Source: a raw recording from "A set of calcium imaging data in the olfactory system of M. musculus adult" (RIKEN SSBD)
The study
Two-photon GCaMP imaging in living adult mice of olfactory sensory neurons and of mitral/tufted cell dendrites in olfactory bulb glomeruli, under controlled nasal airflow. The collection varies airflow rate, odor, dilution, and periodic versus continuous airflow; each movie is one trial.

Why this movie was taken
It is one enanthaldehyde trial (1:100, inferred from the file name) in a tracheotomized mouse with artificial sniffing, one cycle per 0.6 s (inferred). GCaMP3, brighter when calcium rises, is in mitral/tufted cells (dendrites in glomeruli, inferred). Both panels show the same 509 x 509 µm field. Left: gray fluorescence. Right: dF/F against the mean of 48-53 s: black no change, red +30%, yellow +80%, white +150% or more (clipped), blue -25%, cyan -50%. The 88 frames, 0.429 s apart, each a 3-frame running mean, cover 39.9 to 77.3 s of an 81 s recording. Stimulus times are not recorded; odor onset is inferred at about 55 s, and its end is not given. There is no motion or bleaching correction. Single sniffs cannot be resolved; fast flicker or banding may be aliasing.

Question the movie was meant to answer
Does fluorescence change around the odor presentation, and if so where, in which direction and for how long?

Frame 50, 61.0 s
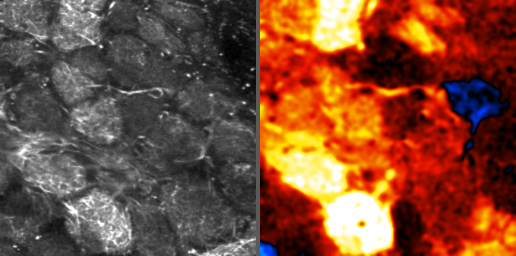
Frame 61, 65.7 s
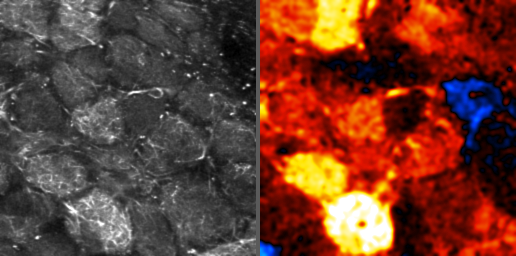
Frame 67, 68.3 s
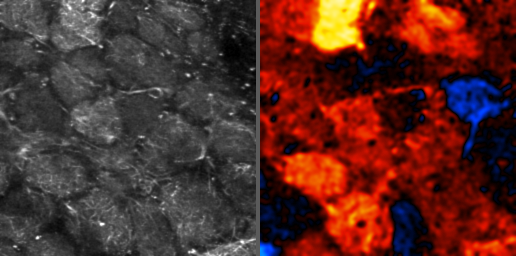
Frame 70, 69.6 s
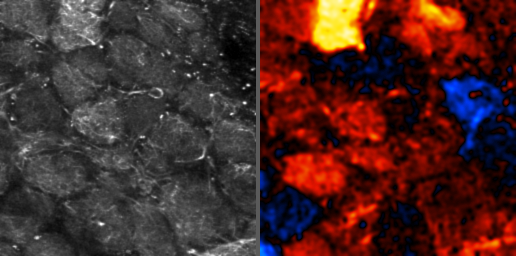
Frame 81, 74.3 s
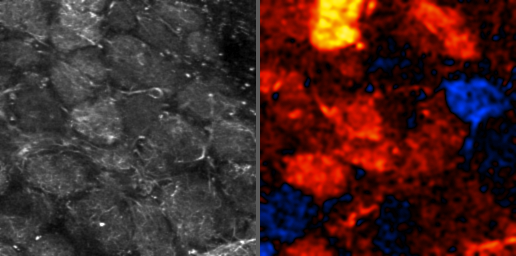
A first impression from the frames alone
Abrupt shared collapse coincides with renewed excitation elsewhere. Seen: the strongest glomerulus, declining slowly until about 67 s, drops to under +40% by 68.3 s, together with several others. Over the same second the edge glomerulus climbs from about +75% to about +105%, and the second elongated responder also rises. Inference: odor offset could end most drive while releasing some channels from lateral inhibition. Alternatively, a change in airflow at the valve could help one receptor channel, or the rise could be a true off-response. Opposite changes across the field at one moment suggest coupling between channels. Stimulus timing is unrecorded, so cause is open.

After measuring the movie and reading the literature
Two glomeruli brighten as most active ones fade
About 13 seconds after an odor response began in a mouse olfactory bulb, most of the glomeruli that were still active faded together while two of them brightened for several seconds, probably an ordinary response to the odor ending.

The decisive tests could not be run: there are no stimulus or airflow times, no repeats, no varied odor duration and no sensory-axon movie. What follows is one event in one trial.

Each glomerulus pools input from one odorant receptor, and mitral/tufted dendrites there report the bulb's output. The response begins at about 55 s. Near 68 s, of 19 glomerular ROIs, 2 rise, 10 fall and 7 do not change. Among the 9 that were still above +30%, 2 rise and 7 fall; none of the other 10 rises. The strongest glomerulus goes from +193% to +30% between frames 64 and 68, while the edge glomerulus goes from +112% to +154% and the elongated one from +51% to +87%, with baseline noise of 1.3%. The dF/F panel agrees in direction and size with the first reader. All quadrants of the edge glomerulus rise. After raster correction the changes coincide to about one frame, and their order is unresolved. Motion is at most 0.25 px around the event, and a 1 px misplacement would change the edge signal by under 2%. The 3-frame mean blurs timing but cannot reverse a sign. The file stops at 77.3 s, before the tails end.

The likeliest trigger is odor offset, an inference. The mechanism is untested. Release from lateral inhibition predicts opposite changes, but the one clearly suppressed glomerulus does not rebound and no weakly active one rises, so a general release is not supported. Recovery of the risers' own sensory axons as odor washes out fits the edge glomerulus, which had lost over half its response, and the slow tails. It fits the elongated one less well, since that had adapted little, and two strongly adapted glomeruli did not rebound. An airflow change is not excluded. Simultaneity is not coupling, because one valve could drive both. Small dips below baseline that I first counted against disinhibition are within noise or baseline drift and are withdrawn.

The record has no paper text and searches did not reach the source paper. Off-responses in the mouse bulb are established. The nearest paper opened, PMC13066794, images mitral/tufted glomerular dendrites, finds offset patterns anticorrelated with odor patterns, and suggests release from inhibition. What is left as new is small: two already excited glomeruli rise further. The finding is real but largely ordinary.

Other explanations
1. Peripheral rebound (0.35). For: the edge glomerulus had fallen from +249 to about +119, and both risers keep a slow tail that suits lingering odor; only glomeruli with sustained activity rose. Against: strongly adapted glomeruli did not rebound (+320 to +14 and +421 to +22, steps -3.3 and -1.5), and the elongated riser had adapted little (72 to 57). Needs axon imaging.
2. Airflow or valve change (0.2). For: no flow record. Against: only 2 of 19 ROIs rise and the rise lasts seconds, though selective airflow sensitivity would allow this.
3. Sniff aliasing (below 0.03). Ripple exists, but no odor window gives a rise above 2% in the two risers.
4. Motion, focus, averaging, scaling or excerpting (below 0.02). Shifts at most 0.25 px; a 3-frame mean blurs timing by about one frame but cannot reverse a sign. In-plane motion was measured; slow focus change was not measured directly. Both panels come from the same data, so their agreement rules out only display error.
5. Spontaneous fluctuation (below 0.03). Baseline contrasts stay within about 5%; but one trial gives one event.

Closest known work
Nearest: PMC13066794 (opened passages). Two-photon imaging of M/T dendrites in mouse glomeruli; odor offset evokes OFF patterns anticorrelated with ON patterns, persisting for seconds or more, with release of inhibition proposed. Same: compartment, signal, offset responses, persistence. Differs: awake mice, GCaMP6f, 5 s odors, many trials, mostly separate ON and OFF ensembles. Left as new: only that 2 glomeruli here rise from an already excited state; the peak-to-post correlation over the field is positive, +0.37, so ON/OFF inversion is not seen.
PMC3578271 (opened passages): OFF responses in 3% of responding juxtaglomerular cells and 2% of responding glomerular regions; they shift with odor duration. Differs in cell type.
PMC4219419 (opened passages): mitral cells occasionally show off-responses, none detected in tufted cells. Cell bodies.
PMC8059884 (opened passages): prolonged glutamate input onto M/T dendrites after offset, so tails can be input-driven.
PMC3610170 (opened passages): apparent offset responses from sniff bursts in awake mice; less likely if sniffing is artificial.
PMC7335155 and PMC4585128 (opened): no passage matched offset or rebound terms.
PMC6367436 (not opened, abstract): strong lateral inhibition is scarce and comes from a handful of scattered glomeruli.

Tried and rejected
General disinhibition: 1 clearly suppressed ROI, no rebound; 0 of 10 weak or silent ROIs rose; not supported.
Adaptation alone as predictor: two strongly adapted ROIs did not rebound; insufficient.
Undershoot at offset: lower-left is about -10% after, but its baseline SD is 4.3% and it was already -10% at f36 before the response; upper-middle is -1.8% with SD 1.4%. My first draft used these dips as evidence; withdrawn.
Fall before rise: order unresolved.
Field-wide ON/OFF inversion: late level against step r = -0.80, mostly return to baseline; peak against post +0.37; not claimed.
Drift, 1 px controls, clipping, repeats and color scale: none explains the rise.
ROIs were placed by hand after seeing the movie, so counts are descriptive and not independent samples.

